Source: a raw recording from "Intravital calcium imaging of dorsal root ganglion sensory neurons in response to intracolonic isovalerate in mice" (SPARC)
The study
The authors image the L6 dorsal root ganglion, exposed by laminectomy, in live isoflurane-anaesthetised mice. They test whether isovalerate (200 μM), given into the colon through a rectal catheter, activates sensory neurons, and whether serotonin signalling is involved. In a separate group, the 5-HT3 receptor antagonist alosetron is given 10 minutes before isovalerate.

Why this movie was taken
It is one of many recordings from male and female mice, made to compare neuronal activity at baseline and after isovalerate, with or without alosetron. This mouse is in the alosetron plus isovalerate group. Grey is GCaMP6s in NaV1.8 neurons, brighter when calcium rises. Single confocal view, 374 frames over about 379 s (about 1 per second), 1.66 µm per pixel, field about 850 µm wide. Enema time and the protocol step covered are not recorded. Images are lightly smoothed, gamma 0.7, with one contrast for the whole movie, so brightness cannot be compared between movies. Movement is not corrected, so tissue shifts or focus changes can mimic signal changes.

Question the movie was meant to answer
Which neurons, if any, change their calcium signal during this recording, when, and in what pattern?

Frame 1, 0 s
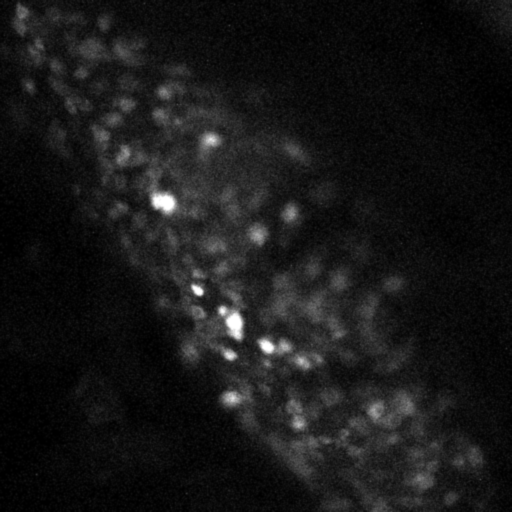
The L6 ganglion holds the cell bodies of sensory neurons, each sending one branch to peripheral tissue and one to the spinal cord. NaV1.8 marks mostly nociceptors, and only a minority of L6 neurons supply the colon. Spikes that invade the soma open voltage-gated calcium channels, and GCaMP6s brightens as calcium enters, then dims over a second or more as it is cleared, so single spikes in a train blur together.

In other work, isovalerate, a microbial metabolite, excites enterochromaffin cells, whose serotonin opens 5-HT3 channels on nearby mucosal nerve endings. Alosetron should block that step, so a remaining response would suggest another route. Whether either compound is aboard at this moment is unrecorded.

Most labelled neurons now sit at a dim level, consistent with low resting calcium, packed along a diagonal band of ganglion. One dim soma near the central cluster looks ring-like, as expected when GCaMP6s is kept out of the nucleus. A few somata, including a touching pair and a cluster near the ganglion's edge, are far brighter. They may be firing, express more sensor, or hold chronically high calcium after surgical injury; blurred cells probably lie out of focus. One frame cannot separate these; changes over time can.

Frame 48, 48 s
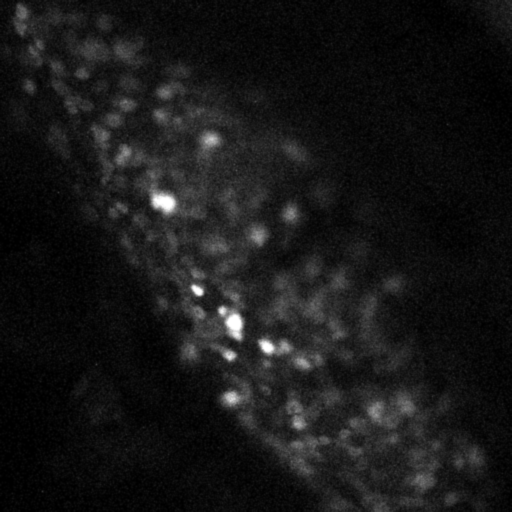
A small set of neurons along the ganglion's edge fires together, led in strength by one small neuron just below the stacked pair of somata past the central cluster. That cell is at rest until 18 s, jumps at 19 to 20 s and is back near rest by about 32 s, as expected when calcium enters with a brief spike burst and is then cleared over several seconds. In the same second or two, weaker rises appear in a narrow profile beside the central cluster (a small soma or stretch of axon), a soma below it, a soma nearer the touching pair and a profile just below that pair. These cells are spread over almost half a millimetre, yet bright neighbours do not jump, so movement cannot explain them. A shared input is likely, but nothing ties it to the colon or isovalerate.

Other cells fire on their own schedule. A soma above the central cluster is raised from about 1 to 8 s, and a ring-like soma further along the ganglion flashes at 7 and 24 s.

The brightest somata hold steady. Several sit at the display ceiling, where modest changes would be hidden, and most other neurons show no clear response.

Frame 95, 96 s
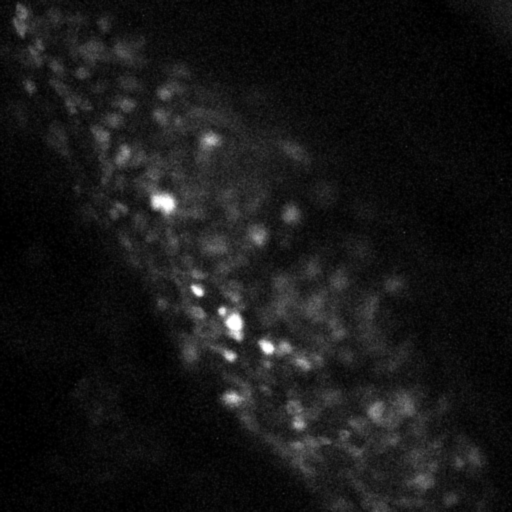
The edge group fires twice more, again with the small neuron below the stacked pair strongest. That neuron jumps at 51 s and at 82 s and returns near rest after each, so its first three bursts, at 19, 51 and 82 s, come about 31 s apart, a nearly regular rhythm so far. The narrow profile beside the central cluster and the soma below it rise within about a second of it both times. The soma nearer the touching pair and the profile just below that pair join at 51 s but not at 82 s, when the burst is also weaker in the small neuron. The profile below the pair fires alone at about 92 s.

Recurrence in the same cells, with recruitment scaling with burst strength, points to a repeating input that they share, perhaps slow contraction of a pelvic organ; three cycles are few, and neither their target nor any drug effect can be read from this.

Two cells keep other timings: the ring-like soma further along the ganglion flashes strongly at 73 s, and a soma beside the central cluster fires at 52 and 77 s. A bright soma on the ganglion's edge dims gradually from about 65 s, by slow calcium clearance or a small focus change.

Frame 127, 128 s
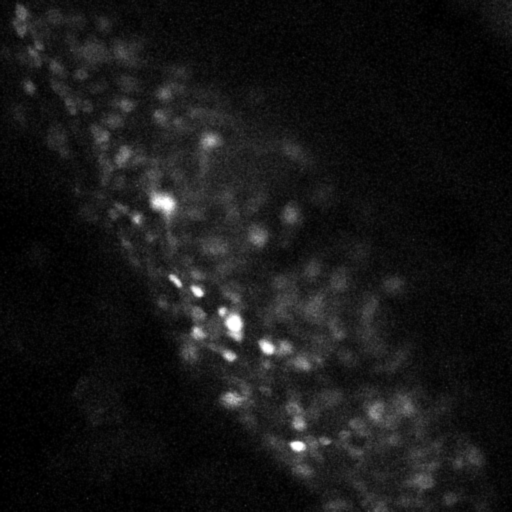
The edge group fires its strongest shared burst yet, and the bursts are drawing closer together. The small neuron below the stacked pair fires from 108 s, falls to near rest by about 120 s, and fires again from 127 s. With its earlier bursts at 19, 51 and 82 s, the gaps run 32, 31, 26 and 19 s, so a roughly regular rhythm appears to be quickening.

At 109 s the narrow profile beside the central cluster, the soma below it and the soma nearer the touching pair rise modestly, to about twice rest. At 127 to 128 s the same three reach about four to six times rest, within a second of the small neuron, and another soma lower on the edge joins. These cells had joined earlier bursts weakly, so the change is in strength more than in membership. Onset within about a second over nearly half a millimetre fits one shared input, such as organ movement or mechanical disturbance, better than a slow glial calcium wave, though fast coupling cannot be excluded.

Outside the group, the soma above the central cluster has a brief transient at 97 to 101 s, and the ring-like soma further along flashes at 108 s.

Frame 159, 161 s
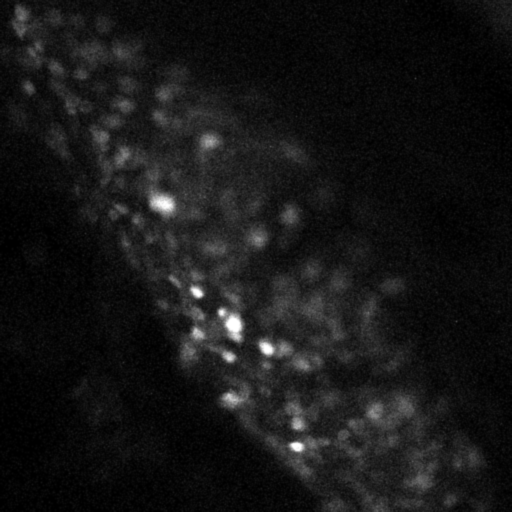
The edge group discharges twice more, first weakly and then strongly. After the 128 s burst, the narrow profile beside the central cluster, the soma below it and the soma nearer the touching pair clear their calcium within a few seconds. The small neuron below the stacked pair takes longer and rests from about 140 to 149 s.

It fires again at 150 s, and all three partners, with the profile just below the touching pair, give small rises at 152 s. It dips by 159 s without reaching rest, then rises again at 161 s as the soma below the narrow profile brightens strongly and the other partners begin to follow. New spikes now arrive before the calcium of the last burst is cleared.

The group therefore still fires together, but the balance differs from burst to burst: the narrow profile led the partners at 128 s, and the soma below it leads at 161 s. Shared input reaching cells of differing threshold, or several overlapping inputs, would give this. Repeated organ movement or surgical irritation could drive it; nothing here identifies isovalerate. A soma away from the edge also fires alone at about 136 s.

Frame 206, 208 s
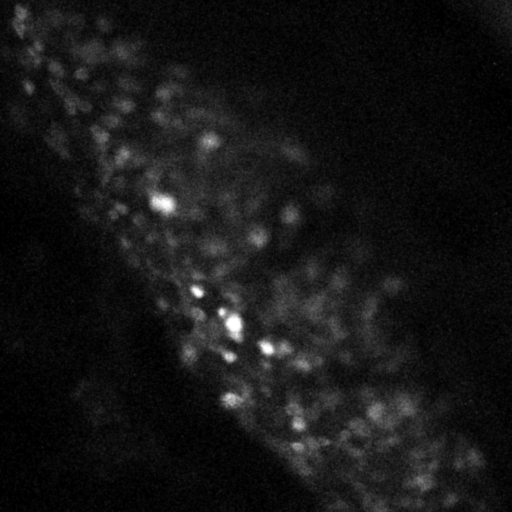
The edge group keeps firing to about 175 s and then thins out. The small neuron below the stacked pair stays raised from 150 s until about 181 s, with peaks near 164 and 171 s, so new spikes arrive before calcium is cleared. At 171 s the narrow profile beside the central cluster gives one of its largest transients, about five times rest, and the soma below it rises again, while the soma nearer the touching pair joins weakly. At 161 s the soma below the narrow profile had responded more strongly, so the input does not weight the cells equally each time.

A smaller burst at 188 s brings only a slight rise in the soma below and almost none in the others. The small neuron then sinks to a low, fluctuating level somewhat above its earlier rest. Weak bursts again recruit few partners, as expected if a shared input must reach each cell's own threshold.

Elsewhere, the soma above the central cluster fires at 163 s and the ring-like soma further along at 169, 189 and 202 s. The bright edge soma, usually steady, swells around 172 s and again from about 203 s, perhaps with firing of its own. Whether the thinning reflects alosetron, a fading stimulus or chance cannot be told.

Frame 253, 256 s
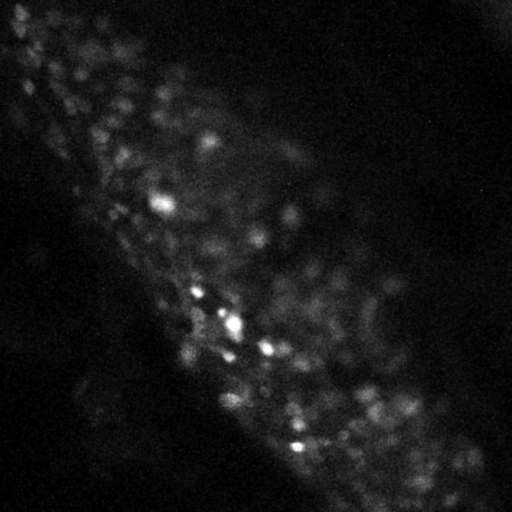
Two larger, blurrier somata deeper in the ganglion, silent since the start, switch on and pulse in step. They first stir near 206 s, rise together at 214 s, and then peak together near 220, 225, 231, 237, 248 and 256 s, a rhythm of about 5 to 11 s. They are about 80 µm apart, and a soma lying between them does not change, so this is paired activity and not focus drift. Matched pulses in two cells suggest a common rhythmic input or coupling between them.

The small neuron below the stacked pair fires at 218, 232 and 248 s, with a return toward rest near 245 s, so its bursts are slower than the deeper pair's pulses. Its edge partners rejoin: the soma below the narrow profile fires strongly at 220 and 249 s, the narrow profile weakly at 220 s and clearly at 249 s, and the soma nearer the touching pair at 249 s. The edge group thus persists beside a newly active pair with its own, faster timing.

The bright edge soma peaks at 229 s and falls to about half by 245 s, while nearby somata do not dim, so its calcium probably fell. What recruited the deeper pair is unknown; without the enema time it cannot be credited to isovalerate.

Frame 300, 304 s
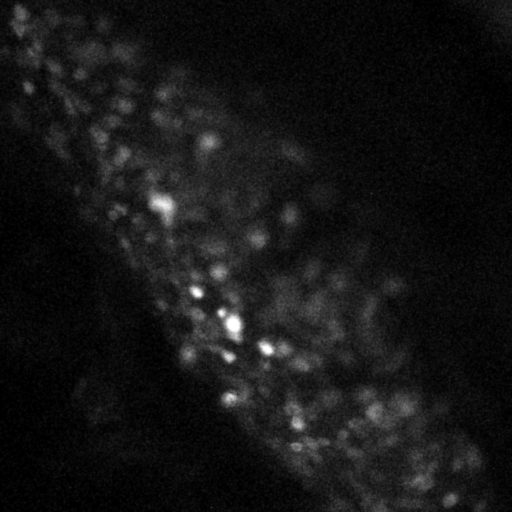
A broad burst at 273 s engages the edge group, the deeper pair and a far-end soma at almost the same moment. Within about three seconds the small neuron below the stacked pair, the narrow profile beside the central cluster, the soma below it and the soma nearer the touching pair rise, along with both deeper somata and a soma near the ganglion's far end. The narrow profile reaches its largest transient, about six times rest. A second round at 281 to 287 s includes most of them. One common disturbance, such as organ contraction or handling, could reach them all.

The small neuron then makes its longest unbroken plateau, from 273 to about 293 s, and is near rest at 305 s, ring-like around a nucleus free of sensor. Closely spaced spikes probably kept calcium entering as fast as it was cleared.

The far-end soma peaks at 273 and 281 s and recovers by about 301 s. The soma above the central cluster, which had fired only brief transients, climbs from 272 s and stays high, and the profile just below the touching pair becomes repeatedly active. The deeper pair goes on pulsing in step, including when the small neuron is falling, so the pair has a timing of its own despite occasional shared events.

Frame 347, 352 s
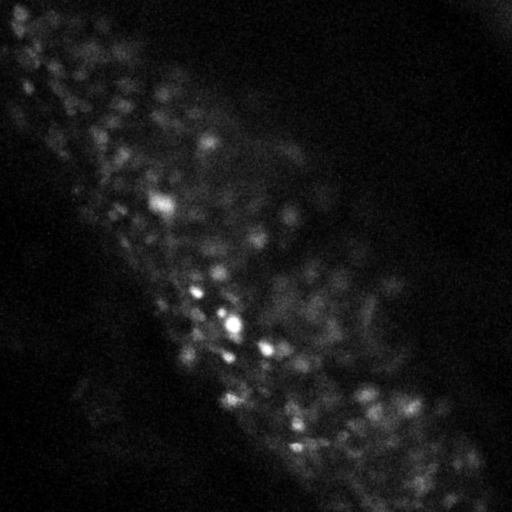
The small neuron below the stacked pair resumes firing, so its silence near 304 s was only a pause. It bursts at 307 to 311 s, rises weakly around 317 s, and fires strongly from 324 and from 339 s, with a dip near 337 s, and is falling at 352 s. New spikes often arrive before calcium is fully cleared.

Its edge partners join selectively. They are almost silent at 308 s, and only the soma below the narrow profile answers at 326 s. At 341 to 342 s that soma gives its largest transient, near five times rest, while the narrow profile beside the central cluster and the soma nearer the touching pair rise modestly; the soma below then fires again at 348 s. Burst strength in the small neuron therefore does not by itself predict recruitment.

The two deeper somata stay raised, with pulses a few seconds apart, many of them matched, as near 307, 318, 324, 337 and 348 s. Both are high while the small neuron dips near 337 s. This favours a drive shared by the pair but largely separate from the edge group's.

The soma above the central cluster holds a steady plateau at about four times rest, suggesting sustained firing. The cause, and any effect of alosetron, remain unknown.

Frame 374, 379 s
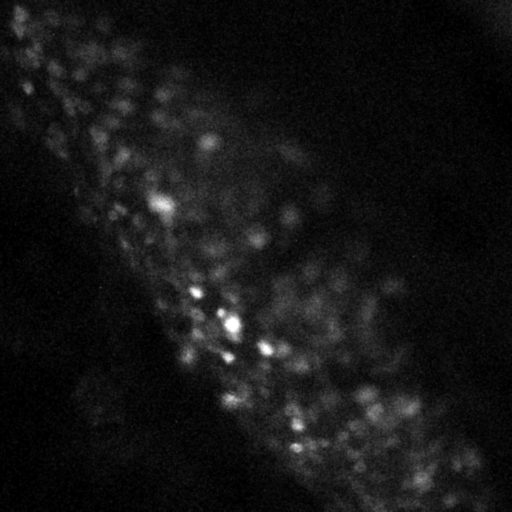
The edge group bursts again near the end and the long plateau wanes. The small neuron below the stacked pair falls close to rest by 358 s, fires from 360 to about 366 s, rests at 374 s and is rising again from 377 s. The narrow profile beside the central cluster and the soma below it fire with it at 362 to 363 s, to about four to five times rest, and the soma below rises again at 377 s. Their repeated pairing with the small neuron supports a shared input.

The soma above the central cluster declines from 352 s, more steeply after 368 s, with a small rebound at 375 s, and ends about half as bright as its plateau but still about twice its rest, probably as its firing wanes. The two deeper somata sink to a low point near 363 s and partly recover, pulsing again by 378 s. The far-end soma that fired at 273 and 281 s brightens again at 376 s.

The recording therefore shows an edge group that fires together, a deeper pair that pulses in step from about 206 s, and several cells with their own timing, while most labelled neurons show no clear response. Without the enema time, neither isovalerate nor alosetron can be linked to this pattern.

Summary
L6 sensory neurons signal with spikes. Spikes reaching the soma let calcium in, GCaMP6s brightens, and clearance over several seconds returns the cell to rest, so brief bursts appear as pulses and sustained firing as plateaus.

Most labelled neurons showed no clear response. A group along the ganglion's edge, spread over almost half a millimetre, fired together from the start. Its most active member, a small neuron below the stacked pair, burst at about 19, 51, 82, 108, 127 and 150 s, then more densely, with a long plateau from 273 to 293 s. Its partners (a narrow profile beside the central cluster, the soma below it, and a soma nearer the touching pair) joined many bursts within about a second, strongly at 128, 162 and 273 s. Two deeper somata were silent until about 206 s, then pulsed largely in step to the end. A soma above the central cluster fired brief transients before a plateau from about 275 to 368 s. Other cells, such as a ring-like soma further along, flashed on their own schedules.

Very bright somata showed no clear pulses, though several were at the display ceiling. The touching pair dimmed slowly while the lower soma of the stacked pair brightened slowly, which fits gradual focus drift as well as biology.

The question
The movie answers most of this. It shows which neurons changed, when and in what pattern: a recurrent edge group (0 to 379 s), a deeper pair recruited at about 206 s, a sustained responder from about 275 s, and a far-end soma firing at 273 and 281 s, recovered by about 301 s, and active again at 376 s. Activity was present from the first seconds and grew after 206 s. At about one frame per second, spike counts and the order of firing within a second are out of reach, and peaks of the small neuron are clipped. Intermittent firing also occurs in other recordings of this dataset, with and without alosetron, so it is no signature of treatment. Without the enema time, neither an isovalerate response nor an alosetron block can be judged.

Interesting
1. The edge group's first bursts came about 31 s apart, then closer together, and later merged into plateaus. A pelvic organ contracting rhythmically, rising excitability or surgical irritation could each do this. I am confident of the recurrence and of the greater time spent raised later; the cause is open. Record colonic and bladder pressure during imaging, and apply lidocaine to the peripheral nerve, which silenced spontaneous firing driven from an inflamed paw (PMC11017743). Persistence would point to an origin in or near the ganglion.

2. Edge neurons up to almost half a millimetre apart fired within about a second of each other. A shared receptive field or organ stimulus seems likelier than a slow glial wave. Synchronous ganglion activity is known after nerve injury, where ATP signalling at the injury site contributes (PMC9908980), and gap-junction coupling between neurons through satellite glia has been reported (reviewed in PMC9916822). Confidence in synchrony is high, in mechanism low. Compare faster imaging before and after a gap-junction blocker such as carbenoxolone, allowing for its off-target effects, and a P2X3 antagonist.

3. The deeper pair began pulsing together at about 206 s, every 6 to 7 s on average, mostly out of step with the edge group but joining it at 273 s. This could mark a new stimulus arriving or a second shared input. Confidence in the onset is high. Log the enema time and repeat with a vehicle enema: onset locked to isovalerate only would implicate it.

